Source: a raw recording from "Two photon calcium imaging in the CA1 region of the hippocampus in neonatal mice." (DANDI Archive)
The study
The authors image hippocampal area CA1 with a two-photon microscope in unanaesthetised, head-fixed mouse pups 5 to 12 days old, in most sessions recording the pups' spontaneous movements at the same time. They study how the activity of pyramidal cells and inhibitory interneurons relates to movement, and whether that changes with age.

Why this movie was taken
It is one recording of many in that collection, not chosen for what it shows, so it may be uneventful. Wild-type pup, postnatal day 7, spontaneous activity with no stimulus; pyramidal cell layer. GCaMP6s (grey, brighter when calcium rises) was delivered by virus at birth and is expressed in both pyramidal cells and interneurons; no marker separates them. One panel, 216 frames, about 0.28 s apart, for 59.75 s; each is an average of 3 raw frames. Pixels are nominally 1 µm (field about 344 x 342 µm). Motion-corrected by the authors, edges trimmed, lightly smoothed, fixed contrast, gamma 0.8; bleaching not corrected. Body movements can still shift the focal plane. Recorded movements (the pup is not visible): long movements 7.9-13.0 s; twitches 16.7, 39.0, 51.5 and 56.0 s; unclassified 28.7-30.9 s.

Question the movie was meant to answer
Which cells change in brightness, when and where, and do the changes bear any relation in time to the pup's recorded movements?

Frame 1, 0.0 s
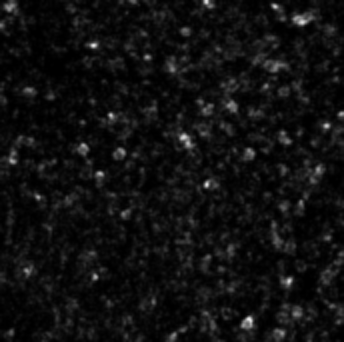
This is the pyramidal cell layer of CA1 in a 7-day-old pup, where tightly packed pyramidal cells share the tissue with scattered interneurons. When a neuron fires, calcium enters largely through voltage-gated channels and binds GCaMP6s. The sensor brightens over a few hundred milliseconds and fades over a second or more, so it reports bursts better than single spikes. In other work at this age, CA1 activity is intermittent and often synchronous, and twitches can trigger it, probably through sensory feedback reaching the hippocampus via entorhinal cortex. GABAergic signalling is still maturing, so the way interneurons shape these events is changing too. The recording asks whether cells become active around spontaneous movements, and which ones.

At this moment no movement is recorded; the first begins at 7.9 s. The network looks mostly quiet: a few dozen somata, roughly 10 µm across, stand out from a dim background of other cells and neuropil. Some form rings around a darker centre, as expected when the sensor stays in the cytoplasm and out of the nucleus. The brightest cells may hold raised calcium or simply express more sensor, and one frame cannot separate these. Nor can brightness alone identify interneurons.

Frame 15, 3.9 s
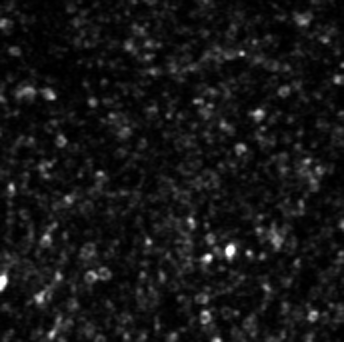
Individual neurons are firing in brief, staggered bursts while the pup is still, so this activity is not a response to any recorded movement. One ring-shaped soma in the lower left brightens by 0.6 s along with a thin process, probably a dendrite that the spikes or synaptic input also loaded with calcium. It fades over the next 2-3 s, as expected from slow calcium clearance and slow GCaMP6s unbinding.

Many somata that stood out at 0.0 s, especially mid-field, have dimmed, so they probably held raised calcium from earlier firing; the network was less quiet than I first suggested. Cells that stayed bright may simply carry more sensor.

By 3.9 s, a looser group has become active in the lower half: a very bright cell at the left edge, already lit at 3.3 s, then several others, including a close pair near the lower centre. Shared input or recurrent excitation could recruit them, but most cells remain dim, so this is no network-wide event. Stable landmarks argue against a large focal shift.

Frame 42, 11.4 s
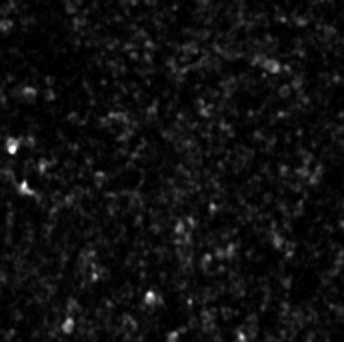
With no movement recorded, the network passes through its first broad recruitment. Cells in both halves of the field keep joining after 3.9 s, so that almost fifty bright somata are lit at 4.4-4.7 s, against about ten at 2.5 s; a smaller crest follows at 6.4-7.5 s. An upper-left soma stays brightest through 4.4-6.9 s, cells below and to its right follow by 6.4 s, and a lower-left cell with fine processes peaks at 7.5-7.8 s. The common crest suggests shared spontaneous drive, with staggered bursts inside it.

New onsets already thin out from about 7 s, before movement begins at 7.9 s, and the movement does not revive them. By 10-11.4 s most cells have dimmed and few brighten: a lower-centre soma, a left-edge soma, and an angular cell below it that climbs steadily from 9.4 s, its processes filling with calcium. Movement feedback could drive these, as could spontaneous activity; the angular shape might suggest an interneuron but cannot establish it.

The brain jolted at 8.6-9.2 s, and the upper-left soma's sudden drop then may be partly focal. Landmarks are back by 10 s, so the wider quieting is probably reduced firing and calcium clearance.

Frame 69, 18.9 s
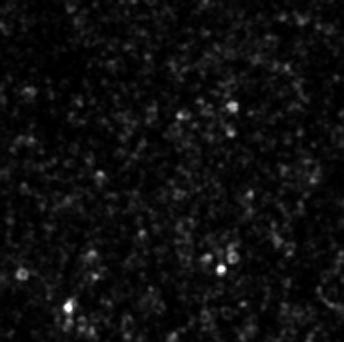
The network goes quiet as the long movement ends, then a different set of neurons becomes active around the next twitch. The angular cell and its processes climb through most of the movement to a maximum at 12.8-13.3 s, then dim over about 4 s once it ends, as expected when firing stops and calcium is cleared. That course would suit a cell driven during movement, although one episode cannot show it. Its left-edge neighbour brightens again at 13.9-14.2 s, after the movement, before fading too. Few other cells are bright at 13.9-15.0 s, perhaps because excitatory drive is low or inhibition lingers.

Activity resumes before the twitch at 16.7 s: a ring-shaped soma at lower left and a lower-centre cell are already bright at 16.4 s, so the twitch cannot have triggered them. More neurons join by 17.8 s, and others by 18.9 s, including a very bright lower-left soma and a small upper-central group. In the lower-centre cluster, three neighbours peak in turn, which suggests staggered bursts.

Twitch feedback could have recruited the later cells, but one loose, small association does not separate this from ongoing spontaneous activity. Persistent landmark somata argue against a focal change as the cause.

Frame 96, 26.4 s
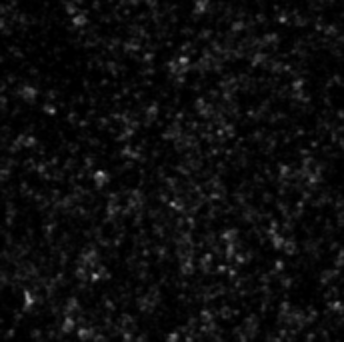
With the pup still, the group active around the 16.7 s twitch falls silent and single neurons fire in turn, so no movement is needed to drive this activity. The left-edge ring-shaped soma and the upper-central group fade first, and the very bright lower-left soma follows by about 21-23 s while the cell just below it peaks. A pair left of mid-field lights from 21.4 s. The strongest event is one upper-left soma: dark at 21.4 s, very bright at 22.8 s and nearly back to baseline by 26.4 s. This fits a strong burst followed by slow calcium clearance and sensor decay. Its neighbours stay dim, arguing against a broad shared drive.

By 26.4 s a small angular cell near the lower-left corner brightens with a short process. It resembles the one active during the long movement but lies about 110 µm from it, and that earlier cell stays dim throughout this stretch of rest. Two neurons of this shape are therefore present, and a link between the first one and movement remains open. Steady landmark somata make a focal change an unlikely cause.

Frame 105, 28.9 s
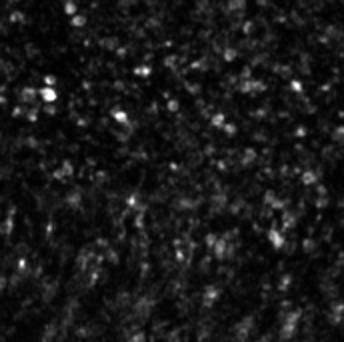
Many neurons across the field are recruited at once, the fastest and widest change so far, and it begins slightly before the recorded movement. Until 28.1 s, firing stays sparse and staggered: the lower-left corner cell fades by about 27.2-27.8 s, a ring-shaped soma left of mid-field lights from 27.2 s, and a bottom-edge cell follows by 27.8 s. At 28.3 s, while the tissue is still sharp, over a dozen scattered somata rise together, including an upper-left pair. By 28.6 s about three dozen are bright, around the recorded onset at 28.7 s. Feedback from the recorded movement could not have started this, unless the pup moved before it was detected; rising shared drive is more likely.

At 28.9 s very bright somata appear in the upper left and elsewhere, while the lower tissue smears as the brain moves. The bottom-edge cell drops out within 0.3 s, too fast for GCaMP6s decay, so some local displacement is real. The ring left of mid-field fades more gradually, as calcium clearance would predict, and most landmark somata remain in place. The burst itself is therefore probably neuronal.

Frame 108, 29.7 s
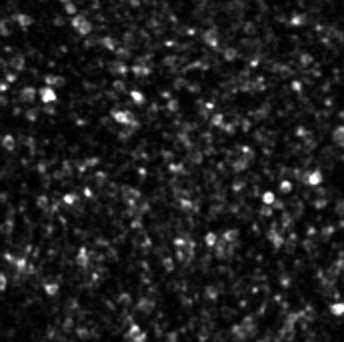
Neurons across the field are being recruited in quick succession during the movement, and the network reaches its most widespread activity so far. By 29.7 s about ninety somata are bright, against fewer than ten at 28.1 s, and the dim tissue between them has also brightened about twofold, as expected if neuropil and weakly labelled cells take part. The smearing seen at 28.9 s has largely cleared and many ring-shaped somata are sharp again. The very bright upper-left soma stays bright, which supports a real calcium rise there.

In the lower right, a round soma lights by 29.2 s and strengthens. Its neighbour and a previously dim ring-shaped cell above it follow by 29.5-29.7 s, while some nearby cells barely change, so refocusing alone cannot explain this. Upper and lower halves are recruited together, without an obvious front.

Sensory feedback from the movement, perhaps amplified by recurrent or still-excitatory GABAergic input, could have enlarged this response. Since many cells rose before the recorded onset, shared spontaneous drive probably started it. The long movement showed no comparable recruitment, so movement does not reliably evoke it.

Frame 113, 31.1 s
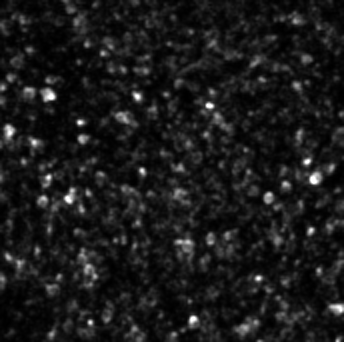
The first neurons recruited during the movement are now calming while a second, smaller set becomes active, so the response is a relay of short bursts, with no sustained synchronous state. The round lower-right soma and its neighbour dim gradually, and the upper-left soma fades only slightly, as expected of calcium clearance and slow sensor decay. That slow course supports real firing there at 28.9 s.

From 30.3 s a bottom-edge soma and a small cell beside the bright right-hand one brighten over several frames. A close pair left of mid-field follows from 30.6 s, then left-edge cells by 30.8-31.1 s, around the movement's end at 30.9 s. Late sensory feedback, recurrent excitation or ongoing spontaneous activity could each recruit them.

Some turnover is probably focal: upper rings fade as a fine process emerges, and a left-edge ring is replaced by a bright body just above it. Stable neighbours make a shift less likely for the gradually rising cells.

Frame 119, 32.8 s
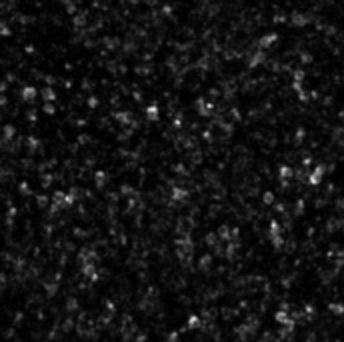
Most neurons recruited around the movement have now stopped bursting and are clearing calcium, so the response does not sustain itself once the pup is still. The bright upper-left soma, the left-edge cells, the pair left of mid-field and the round lower-right soma all dim steadily over 1-2 s while staying in place. That course fits slow clearance and GCaMP6s decay better than a new focal jump, and some fading somata again show rings around their nuclei.

Meanwhile a few cells fire in turn. A soma just below the upper-left one rises by 31.7-32.0 s, and a lower-right cell brightens over the same frames. An elongated upper-right pair follows by 32.5 s. At 32.8 s a mid-upper soma and several right-hand cells light nearly together, 1.9 s after the movement ended. Delayed feedback is possible, but this looks more like the sparse spontaneous firing seen earlier at rest.

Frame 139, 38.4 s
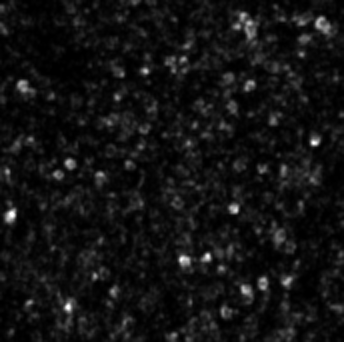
The network first falls nearly silent after the movement, then is recruited again while the pup is still. The right-hand soma peaks near 33.6 s and fades with the other late-firing cells. By 35.6-36.4 s only a few somata are active, including three lower-right cells that peak in turn over about 2 s, as in the staggered bursts seen earlier at rest.

Between 36.4 and 37.5 s neurons spread across the field light up: a lower-centre pair, a soma above it and a lower-right group. By 38.4 s upper-right clusters and upper-left, left-edge and lower-left somata join. A landmark soma left of mid-field holds its position and fading rings remain visible, so refocusing is an unlikely cause.

This build-up starts over 1 s before the 39.0 s twitch, so feedback from that twitch cannot have started it. Shared spontaneous drive, perhaps amplified by recurrent excitation, is more likely. Activity also rose before the events at 16.7 and 28.7 s; a common upstream drive is possible, but so is coincidence.

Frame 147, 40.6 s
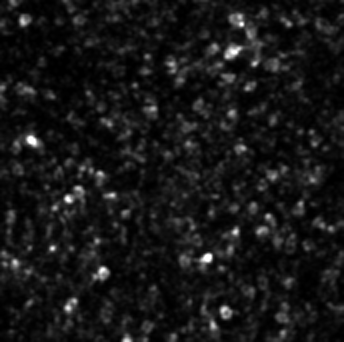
About a second after the 39.0 s twitch, a new set of neurons is recruited together while the pre-twitch group clears its calcium. The left-edge soma, the pair left of mid-field and the upper-right clusters dim steadily through 39.7 s. The first risers after the twitch are few: a ring-shaped lower-right soma by 39.2 s, then the right member of the lower-centre pair, which brightens as its neighbour fades. A left-hand soma lights abruptly at 39.7 s.

Between 39.7 and 40.3 s recruitment widens to an upper-right soma, two touching left-hand cells, a ring-shaped lower-left cell, an upper-left corner soma and a right-hand group, mostly still bright at 40.6 s. The lower-centre pair and lower-right ring stay in place, so a focal shift is an unlikely main cause.

In anaesthetised neonatal rats, touch-evoked hippocampal sharp waves peak about 0.2 s after the stimulus [PMC10217913]. The two earliest risers would suit such feedback; the main group, 0.7-1.3 s after the twitch, is late for it. Recurrent or still-excitatory GABAergic input might have spread a first response, but the pre-twitch build-up makes a second spontaneous wave at least as likely.

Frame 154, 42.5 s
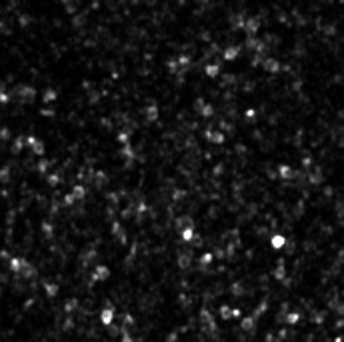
The neurons recruited after the 39.0 s twitch are now clearing calcium, and a different scattered set takes over with no new movement recorded. The left-hand soma, right member of the lower-centre pair, lower-right ring and upper-right somata all dim over about 2 s, and several again show dark nuclei.

A bottom-left soma lights abruptly at 40.9 s and stays bright. By 41.7 s a small upper-right soma and one left of mid-field are active. A lower-centre soma lights at 42.0 s, while a right-hand soma climbs over 42.0-42.5 s to become the brightest cell, probably through repeated spiking. Neighbours of both stay dim.

These onsets, 2-3.5 s after the twitch, are late for direct sensory feedback. They look more like staggered spontaneous bursting, although lingering network excitation is possible. Some faint right-hand cells vanish between 41.1 and 41.7 s, perhaps through slight focal drift, but persistent rings and gradual rises support real firing.

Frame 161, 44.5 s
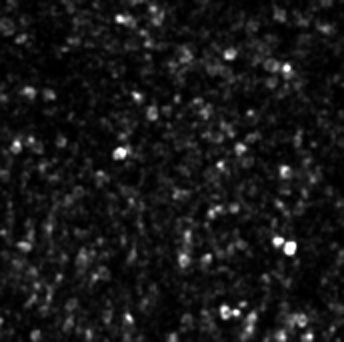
The network quiets, then a new scattered group of neurons fires nearly together with no movement recorded, almost 5 s after the last twitch and 7 s before the next. It starts as sharply as the wave that followed the 39.0 s twitch and is about as large, so spontaneous shared drive, perhaps amplified by recurrent excitation, can by itself produce such a wave.

Until 43.4 s the active cells mostly clear calcium, with few new onsets. By 43.9 s a soma left of mid-field, one near the upper-left edge, a ring-shaped cell of the lower-right pair and the neighbour touching the bright right-hand soma have all lit up. That neighbour was already a faint ring in place and brightens further through 44.5 s, which supports sustained firing; its dark nucleus is probably masked by glare from the bright cytoplasm. A small upper-right soma and an upper-left one follow by 44.2 s.

The bottom-left soma dims steadily over about 2 s, the pace of ordinary calcium clearance, and rings hold their positions, so this is real recruitment. Even so, most cells remain dim.

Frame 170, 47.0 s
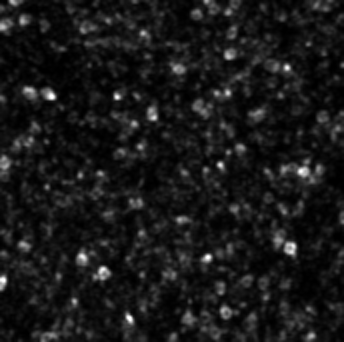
The network settles into another lull, then begins a new spontaneous recruitment with no movement recorded, over 7 s after the last twitch and more than 4 s before the next. The bright cell of the right-hand pair clears its calcium over 1-2 s and its dark nucleus reappears, confirming that it had been masked at the peak. The soma left of mid-field and several bottom cells fade alongside it.

A few neurons fire against this decline: a lower-centre soma and the right member of the upper-left pair rise by 45.0 s and stay bright beyond 46 s, which suggests repeated spiking. A ring-shaped lower-left soma follows at 46.1 s.

By 46.7-47.0 s recruitment widens to a right-hand cluster, upper-left corner cells, an upper-central soma and left-edge somata. Shared intrinsic drive could produce this. Several faint lower-right rings appear together, so slight refocusing may contribute, but the right-hand pair and lower-centre soma hold their positions.

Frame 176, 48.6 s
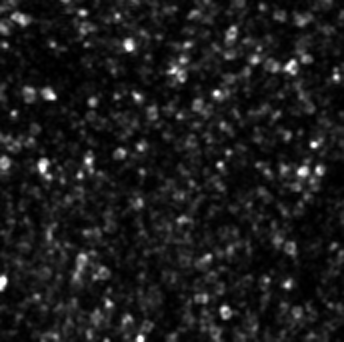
The recruitment that began before 47.0 s holds for about a second and then swells into a second, larger crest: about seventy somata are bright at 48.6 s, the strongest activity so far apart from that around the 28.7-30.9 s movement. The pup is recorded as still, almost 10 s after the last twitch and nearly 3 s before the next, so spontaneous drive can recruit the network this widely without movement.

The wave passes as a relay. The lower-right ring and a mid-field soma dim steadily in place, as expected of slow clearance, while the upper-left pair and the right-hand soma stay bright, probably through repeated spiking. An upper-right ring-shaped cell lights by 47.5-47.8 s. From 47.8 s several somata left of mid-field rise over a few frames. At 48.4 s an upper-left soma lights abruptly, and an upper-central cluster and an upper-right soma strengthen. These staggered onsets suggest sequential bursts within a period of raised excitability. In the upper-central cluster, small bright bodies replace a single soma, so slight focal drift may contribute there; landmarks elsewhere hold.

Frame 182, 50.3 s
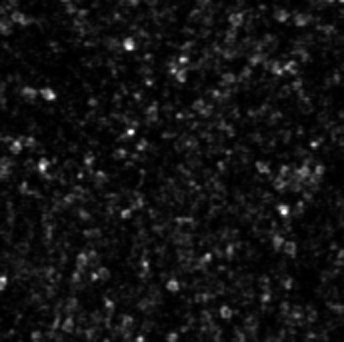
The network is winding down into another lull: most neurons recruited since about 47 s have stopped bursting and are clearing calcium. The left-hand soma, the bright right-hand soma and the upper-right ring-shaped cell dim over 1-2 s in place, and the ring around a lower-centre soma's nucleus becomes clearer. The upper-left soma fades only a little, probably because it is still spiking.

Only a few scattered neurons fire against this decline. A lower-right soma lights at 49.5 s and stays bright, a small soma left of mid-field strengthens over 49.5-50.0 s, and a lower-centre ring-shaped cell rises by 49.7-50.0 s. Another soma left of mid-field is bright by 50.0-50.3 s. Their neighbours stay dim, so these look like individual bursts.

The next twitch comes at 51.5 s. Unlike the build-up before 39.0 s, activity here is falling 1-2 s beforehand, which weakens the idea that a common drive regularly recruits CA1 before movement, although a late rise remains possible.

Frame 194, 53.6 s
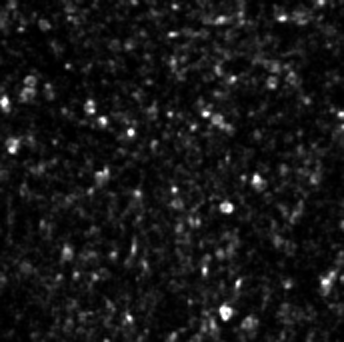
The network is at its quietest for about 14 s around the 51.5 s twitch, then neurons across the field are recruited in a slowly building wave. Earlier active cells clear their calcium through 52.0 s; just before the twotch only a few cells, such as a soma right of mid-field and one near the upper-right edge, brighten. The late pre-twitch rise I left open therefore did not occur, unlike before 39.0 s.

From 52.2 to 52.5 s two small, elongated lower-right profiles and a left-hand soma light up. By 53.1 s a ring-shaped soma above those profiles, the already visible lower ring and a left-edge cell are bright, and a soma left of mid-field fires again. More join by 53.6 s, including a right-edge cell with a process. The dim lower-right pair stays in place, so refocusing cannot explain most onsets.

Touch-evoked hippocampal responses in neonatal rats peak about 0.2 s after the stimulus [PMC10217913], so the main recruitment, from 1.3 s after the twitch, is too slow for direct feedback. The first few cells might have been triggered by the twitch, with recurrent or still-excitatory GABAergic input spreading their activity. Similar waves arose at rest near 44 and 47 s, so a spontaneous wave is equally plausible.

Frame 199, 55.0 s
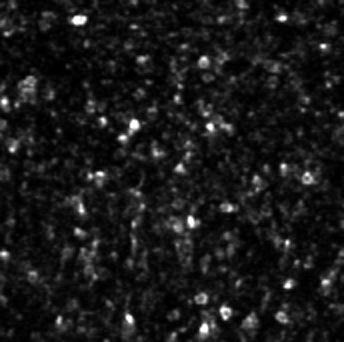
Recruitment keeps spreading as a relay. Neurons active at 53.6 s stop bursting and clear calcium while others take over, 2.4-3.5 s after the 51.5 s twitch and 1-2 s before the next. The soma right of mid-field and the right-edge cell dim gradually, and a bright lower-right soma again shows its dark nucleus.

A bottom-centre soma, a small lower-right cell and a bottom-right ring rise from 53.9 s. An upper-left soma follows at 54.2 s and strengthens. By 54.5-54.7 s a soma left of mid-field and one member of a lower-centre pair brighten steeply, while its partner stays dim. A right-hand ring and an upper-central soma follow through 55.0 s.

These later onsets are probably recurrent spread or spontaneous drive, since direct twitch feedback should arrive sooner. The upcoming twitch cannot have caused them. Slight focal drift may blur the upper-left pair, but gradual rises in place support real firing.

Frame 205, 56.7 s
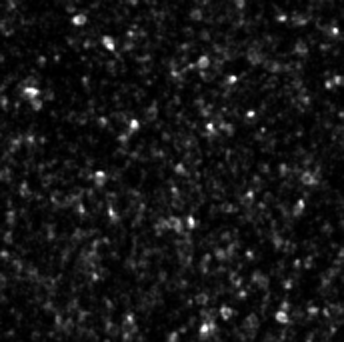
The network quiets just before the 56.0 s twitch, then a scattered few neurons fire within about 0.7 s of it. Through 55.9 s most cells recruited earlier are clearing calcium: the bottom soma left of centre and the lower-centre ring dim steadily, and the bright upper-left soma loses its glare and shows its darker centre.

An elongated upper-left soma is the clearest new event, barely visible at 56.1 s and bright by 56.4-56.7 s with a thin process, probably a dendrite loaded with calcium. Two small somata right of the upper centre and an elongated right-hand cell rise over the same frames, while the bottom-right ring brightens again. This timing fits twitch feedback, and is somewhat earlier than the waves after 39.0 and 51.5 s.

However, a soma in the left-hand cluster and one left of the lower centre were already rising by 55.6-55.9 s, so spontaneous firing contributes. Landmarks hold their positions, arguing against a large focal shift.

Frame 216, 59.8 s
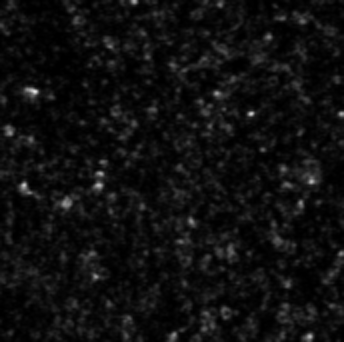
The network sinks into a lull after the 56.0 s twitch, and no delayed wave like those after 39.0 and 51.5 s follows. The elongated upper-left soma and its process dim in place over about 3 s, as do the bottom-right ring and the right-hand elongated cell, fitting calcium clearance. A small right-edge pair fades faster, losing much of its signal within about a second of 56.7 s, which fits briefer bursts; landmarks hold, so no focal change is needed to explain the quieting.

Few neurons oppose the decline. A right-edge soma is bright by 57.2 s. From 58.6 s a small left-hand group fires. One member is the angular cell with processes that was active during the long movement: at the same place and with the same shape, it brightens through 59.8 s, more weakly than before. One just below an already visible soma rises with it, and another follows by 59.8 s. More than 2.5 s after the twitch, this looks spontaneous, so the angular cell does not need movement to fire.

Over the minute, then, sparse bursting and broad waves occurred with and without movement. Some recruitment followed movements, but inconsistently; one recording cannot establish causation.

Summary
In this postnatal day 7 CA1 pyramidal layer, spiking neurons admit calcium, GCaMP6s brightens, and the signal halves over about 1-2 s as calcium is cleared and the sensor unbinds. Scattered neurons fired brief bursts throughout, and repeatedly the bursts gathered into waves. The first came at rest: almost fifty bright somata at 4.4-4.7 s, with a smaller crest at 6.4-7.5 s. Recruitment was already tapering when the long movement (7.9-13.0 s) began; most active cells then dimmed and only a few brightened. From 13 to 28 s firing was sparse, with a loose group around the 16.7 s twitch. The largest wave began at 28.3 s, just before the unclassified movement, and lit about ninety somata by 29.7 s; the tissue smeared briefly at 28.9 s, but most landmarks held. Later waves came at 37.0-38.4 s, before a twitch; 39.7-40.6 s, after it; 43.6-44.7 s and 46.7-48.6 s, at rest; and 52.8-55 s, after the 51.5 s twitch. Each passed as a relay, with early cells clearing calcium while others rose. A few cells fired near the 56.0 s twitch, and the network ended in a lull. Shared spontaneous drive, recurrent excitation and sensory feedback could all contribute.

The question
The movie answers partly. It shows clearly that scattered individual somata across the field brighten and fade, and when they do so. The link with movement is weak. Recruitment was broadest around the 28.7 s movement (29.2-29.7 s), yet started just before its recorded onset. Waves followed the 39.0 s twitch by 0.7-1.3 s (40.6 s frame) and the 51.5 s twitch by 1.3 s or more (53.1-53.6 s), later than the roughly 0.2 s of touch-evoked hippocampal responses in anaesthetised neonatal rats [PMC10217913]. The long movement recruited few cells, and the 56.0 s twitch only a few, without a delayed wave. Waves as large arose at rest (4.7, 44.5, 47.0 and 48.6 s). Counted over the four twitches here, new onsets in the next 2 s were no commoner than at randomly shifted times. In another recording from the same pup, two of four twitches were followed within about 1 s by clear waves, one of which was already building beforehand, so an association is possible that this minute is too short to show. Nothing here separates pyramidal cells from interneurons.

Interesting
First, some cells became active before three recorded movements (16.4, 28.3 and 37.0-38.4 s), but activity was falling before 51.5 s. A common upstream drive might sometimes engage hippocampus and motor circuits. Confidence is low. Movement-triggered averages across many pups, compared with time-shuffled movements, plus muscle recordings to detect earlier onsets, would test this.

Second, the waves passed between scattered cells in both halves of the field while close neighbours often stayed dim. This could reflect sparse connections or distributed assemblies instead of local spread. I am fairly confident of the scattered pattern, but not of any repeating order. Extracted traces could show whether the same sequences recur, and blocking glutamate or GABA-A receptors locally could test the mechanism.

Third, an angular left-hand cell with processes brightened steadily through the long movement from 9.4 s to 12.8-13.3 s, while most active cells dimmed, and faded over about 4 s once the movement ended. It stayed dim during the 28.7-30.9 s movement and brightened more weakly, with no movement recorded, at about 33, 49.5-51 and 59-59.8 s. A similar cell seen at 26.4 s lies about 110 µm away and is a different neuron. The first cell might be an interneuron driven during prolonged movement. Confidence is low; more long movements, an interneuron marker and targeted silencing would test it.

